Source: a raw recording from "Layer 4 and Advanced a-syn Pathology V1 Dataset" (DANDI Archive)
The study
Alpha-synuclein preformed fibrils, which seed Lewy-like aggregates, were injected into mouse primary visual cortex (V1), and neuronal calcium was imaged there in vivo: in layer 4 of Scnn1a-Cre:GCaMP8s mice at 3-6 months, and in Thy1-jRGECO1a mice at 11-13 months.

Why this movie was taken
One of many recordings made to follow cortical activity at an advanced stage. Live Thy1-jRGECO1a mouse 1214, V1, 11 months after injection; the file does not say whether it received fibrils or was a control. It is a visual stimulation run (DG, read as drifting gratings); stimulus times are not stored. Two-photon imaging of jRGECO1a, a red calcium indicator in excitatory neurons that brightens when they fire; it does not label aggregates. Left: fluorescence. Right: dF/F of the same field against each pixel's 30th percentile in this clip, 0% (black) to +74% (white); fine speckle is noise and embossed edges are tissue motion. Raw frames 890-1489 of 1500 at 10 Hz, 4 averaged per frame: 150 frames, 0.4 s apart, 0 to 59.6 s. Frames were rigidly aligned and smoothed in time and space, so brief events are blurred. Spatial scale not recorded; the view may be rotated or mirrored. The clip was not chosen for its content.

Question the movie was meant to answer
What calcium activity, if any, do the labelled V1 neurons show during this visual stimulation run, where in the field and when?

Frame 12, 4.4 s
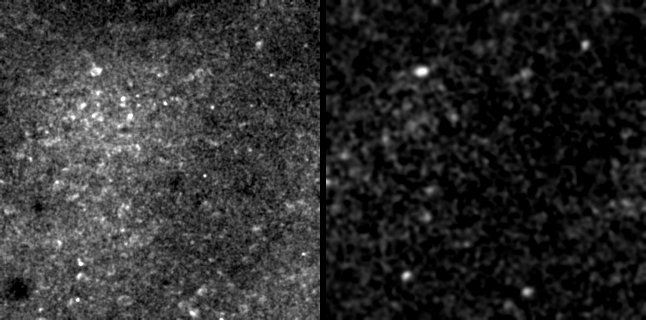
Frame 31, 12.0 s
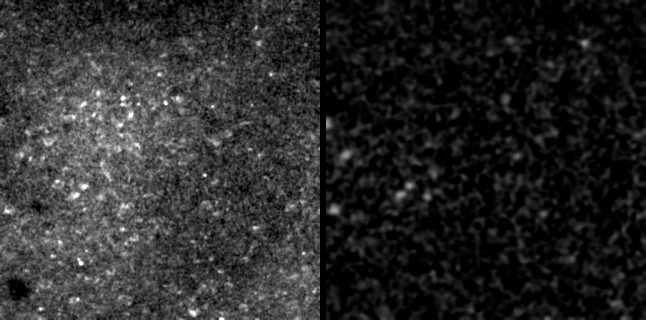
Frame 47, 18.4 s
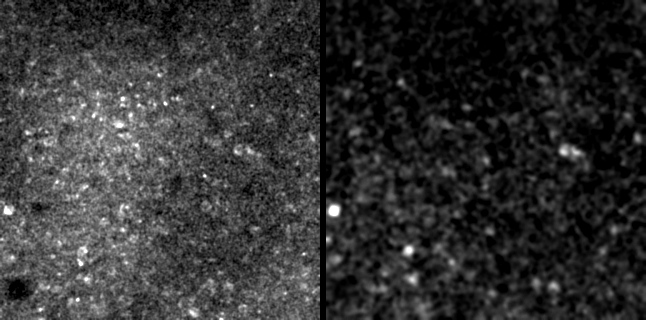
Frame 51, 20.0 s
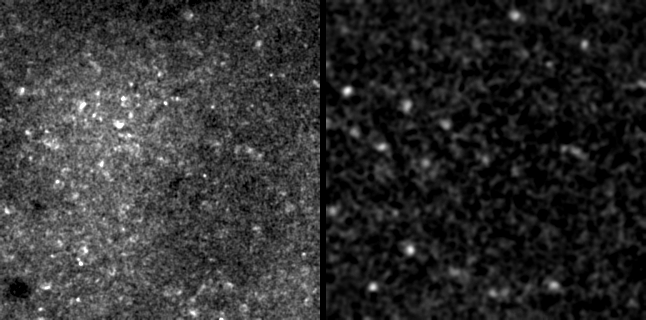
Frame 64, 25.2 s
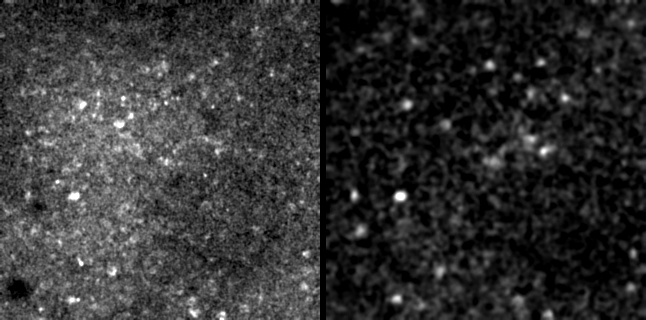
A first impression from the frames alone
A scattered set of neurons active at 1.6 to 4.4 s appears to fire again together at 34.0 to 35.6 s. Seen: a cluster-edge cell, a mid-lying cell, a cell near the vessel-side border and a cell beside the vessel are raised at 3.2 s, and sources at nearly the same four places are raised at 34.0 s. A cell at the border on the vessel's end is active at 4.4 s and at 34.0 to 35.6 s. Most other active sets are different, so the early set did not simply drop out. The notes describe these bouts as separate turnover and never link them. Known: V1 ensembles are reactivated both by repeated stimuli and spontaneously. Inference: the gap of about 30 s could mark a repeated grating or a recurring internal ensemble. A return of the same focal plane could also re-expose the same cells. Matching was by eye, so chance overlap is not excluded.

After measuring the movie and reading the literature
Same few visual-cortex cells fire together twice
In one mouse shown what are read as moving stripes, six scattered visual-cortex cells lit up together twice, about 31 seconds apart and more alike than chance, but only part of the active group came back and the cause of its return is unknown.

The tests that would name the cause, alignment to the gratings and to running, cannot be run: neither is stored. What follows concerns one mouse, one movie and two bouts.

The first reader saw scattered neurons fire early and again half a minute later, and could not exclude chance. The co-firing is there. Six of six named cells brighten at 1.6-4.4 s and again at 33-35.6 s, with centres moving less than 2 pixels. Among 194 traced cells no other widely separated pair of moments is as alike (r = 0.60; shift null 95% 0.38). Six strongly active cells are shared, of 15 early and 9 late, where about one is expected from cells of matched activity (p = 0.0002).

The evidence has limits. Picking cells from the resting image rather than from their activity drops the similarity to 0.39, barely above the 95% null, and another pair is then higher, although the overlap remains 4 of 8. A null that moves cells as only two groups reaches 0.60 in 2.4% of runs. Several bright early cells stay quiet later. It is an overlapping set, not a replay.

Focus is an unlikely cause. Fine background texture is no more alike for these moments than for random ones, and the match survives removal of background components, though the coarse brightness pattern is alike. Averaging and smoothing blur about a second and cannot link bouts 31 s apart. A 60 s excerpt cannot say how often the set returns.

Mean fluorescence has a 4-second rhythm in four of four grating movies and neither of two spontaneous ones, suggesting a 4-second stimulus cycle (inference). The return lag, best at 30.4-31.2 s, only just allows eight cycles at the edge of its range, this movie follows the cycle weakly, and the six cells do not lock to it. The same mouse's spontaneous run also has a recurrence, with possible focus influence. A repeated grating (0.45) and an internal or behavioural cause (0.4) are therefore nearly level.

The set could not be followed elsewhere: the one overlapping field holds one of the six, and it did not co-fire with the two other shared members.

Recurring V1 ensembles with partial turnover are published with very similar analysis (PMC8376248), as are stable grating responses (PMC8397766). This adds one instance and no principle. Treatment is unknown, so nothing here bears on synuclein disease. The stimulus log, behaviour and all 1500 frames would decide.

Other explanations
1) Internally recurring ensemble or behavioural state, about 0.4. FOR: poor fit to the 4 s cycle; the same mouse's spontaneous run also has a recurrence (14.4 vs 30.8 s, r 0.53, null 99.8% 0.45, 5 cells shared of 12 and 9). AGAINST: that pair's background is also alike (97th percentile), and members visible in the other DG run do not co-fire. No behaviour is recorded.
2) Focus return or motion, about 0.07. FOR: background and population similarity correlate over the whole clip (rho 0.37); coarse brightness pattern is alike for this pair (97th percentile). AGAINST: fine background at chance for this pair, survival of regression, lateral residuals at most 0.4 px.
3) Chance overlap, about 0.08. FOR: activity-independent ROIs give a similarity only just above the null 95%, and a two-group co-activity null reaches 0.60 in 2.4%. AGAINST: activity-matched overlap p 0.0002 in both ROI sets; other nulls.
4) Processing: four-frame averaging, 1-2-1 smoothing and the 30th-percentile baseline blur onsets and widen bouts, but reach about 1 s and cannot link moments 31 s apart. Traces came from the left panel, so not from the dF/F display. The 60 s excerpt does limit the finding: it shows only two bouts and cannot show whether they are typical of the 150 s run. The clip was not chosen for content. No duplicated frames.
5) Screen light leak: the global rhythm scales with tissue brightness (r 0.81) and is weak in a dark hole (slope 0.13); surround subtraction was applied.

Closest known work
PMC8376248 (passages opened) is nearest: mouse V1 ensembles in spontaneous and grating-evoked activity, found with vector similarity and circular-shift surrogates, recur within sessions and over weeks, with partial membership turnover. Same: repeated co-activation of a partly overlapping set. Different: GCaMP6, known grating times, long sessions, no fibrils. Left as new: only another instance, in jRGECO1a, in a mouse of unknown treatment; no new principle.
PMC8397766 (passages opened): grating responses in V1 are stable across repeats and sessions.
PMC7018721 (abstract only): sparse V1 cells reliably represent natural images.
PMC8643497 (passages opened): striatal fibril seeding raises whisking-related activity and correlations in S1; the passages read make no claim on recurring V1 sets.

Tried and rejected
First shift null was invalid because circular wrap made end frames neighbours; redone. A 31 s cycle of the whole population: no clear peak. Light leak as a stimulus clock: rejected. Locking of the six to 4 s: none. Same ensemble in the overlapping DG run: no co-firing, three members only. Fixed firing order: not supported, cell lags 30.1 to 31.8 s. Activity-independent ROIs: similarity weakens to 0.39, overlap holds.

